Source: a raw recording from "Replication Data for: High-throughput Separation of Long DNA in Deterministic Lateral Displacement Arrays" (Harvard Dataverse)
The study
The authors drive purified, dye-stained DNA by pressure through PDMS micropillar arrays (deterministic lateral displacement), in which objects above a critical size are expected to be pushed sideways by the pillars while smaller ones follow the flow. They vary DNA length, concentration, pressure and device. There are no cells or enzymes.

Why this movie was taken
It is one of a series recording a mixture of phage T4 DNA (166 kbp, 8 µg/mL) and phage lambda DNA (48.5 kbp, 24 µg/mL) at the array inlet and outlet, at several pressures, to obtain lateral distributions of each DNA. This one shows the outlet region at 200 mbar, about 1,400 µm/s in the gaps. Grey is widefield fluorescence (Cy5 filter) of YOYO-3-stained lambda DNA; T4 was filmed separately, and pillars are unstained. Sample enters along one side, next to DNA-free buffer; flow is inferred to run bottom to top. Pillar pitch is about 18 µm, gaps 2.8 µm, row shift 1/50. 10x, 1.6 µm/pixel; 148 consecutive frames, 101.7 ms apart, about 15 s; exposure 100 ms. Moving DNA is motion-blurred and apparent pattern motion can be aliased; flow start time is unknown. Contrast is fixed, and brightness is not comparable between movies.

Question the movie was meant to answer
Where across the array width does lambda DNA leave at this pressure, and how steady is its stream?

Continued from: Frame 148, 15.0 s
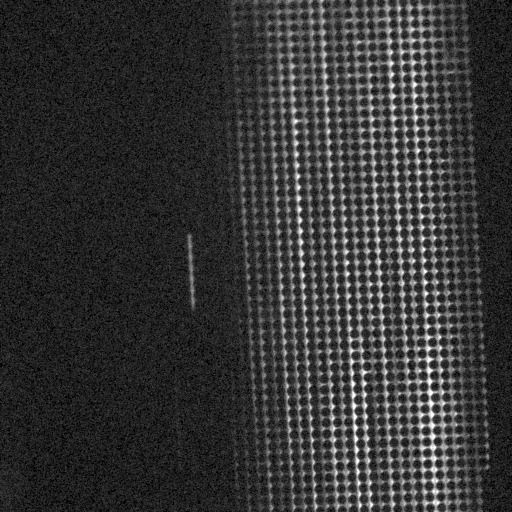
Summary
Pressure-driven flow carries YOYO-3-stained lambda DNA through the pillar array. Coils that behave as small should zigzag with the flow, while those that behave as large should be bumped along the tilted columns. From 0 to 15 s, lambda occupied about 22 columns beside one wall, with its richest lanes slightly inside it. DNA travelled as concentrated packets at roughly 1,000 µm/s in the band's core, faster (about 1,200 µm/s) on the buffer flank and slower (about 550–750 µm/s) in the DNA-poor lanes by the wall, so most molecules were replaced in under a second. Packets kept to their columns, with no detectable crossing over nearly 40 rows. At the upstream end, rich loads often appeared in successively more wallward columns, about 0.2–0.3 s per column (2.4–3.4, 9.3–10.7 s). The flank emptied and refilled (4.8–5.3 s), sharpened (10.5 s) and split into a dense edge and sparse fringe (11.6–12.5 s). A long DNA-rich body passed near the far wall at 5.7–6.5 s, and a compact one through the buffer at 15.0 s. The patchiness seems to be inherited from upstream, but its origin is not shown.

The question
Partly answered. At 200 mbar, lambda leaves in a band about 390 µm wide at its base and 300 µm at half its plateau, against the sample-side wall. A companion T4 recording shows the array to be about 30 columns (530 µm) wide, so lambda fills roughly three quarters of it; compare 0.0, 4.8, 6.5, 10.5 and 15.0 s. The band has no trend over 15 s: its well-loaded edge wanders by about one column (standard deviation), four or five at the extremes, while the fringe moves less. The internal load changes within about one transit, so a time-averaged profile is needed. In companion recordings lambda sits closer to the wall at 1,000 mbar and slightly farther from it at 100 mbar, where T4 peaks near lambda's buffer-side edge. Keeping to tilted columns is what bumping would look like, but less than one 50-row period is visible. Net displacement needs the inlet profile, and separation at this pressure needs T4.

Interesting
1. Rich loads reach wallward columns later. Faster flank lanes would skew loads that began level, and similar recordings at 100 mbar show about twice the delay, as such skew predicts. Related work puts vertical stripes in pillar arrays down to uneven sample concentration and viscoelastic focusing in the inlet [PMC10893274]. I am confident of the pattern, less of its cause. Film inlet and outlet together, lower the concentration, and add an inert tracer.

2. Rare DNA-rich bodies travel far outside the band. The one at 6.2 s, probably over 100 µm long after allowing for blur, ran one lane from the opposite wall, as something fully bumped would. I am moderately sure they are DNA. DNase treatment, simultaneous T4 and lambda imaging and short exposures would test this.

3. Faint objects in the buffer move at about 1,350 µm/s, but the long body at about 930 µm/s. It may drag on pillars, or flow may be slower beside the far wall. Confidence is low because few were seen. Track beads across the whole width at high frame rate.

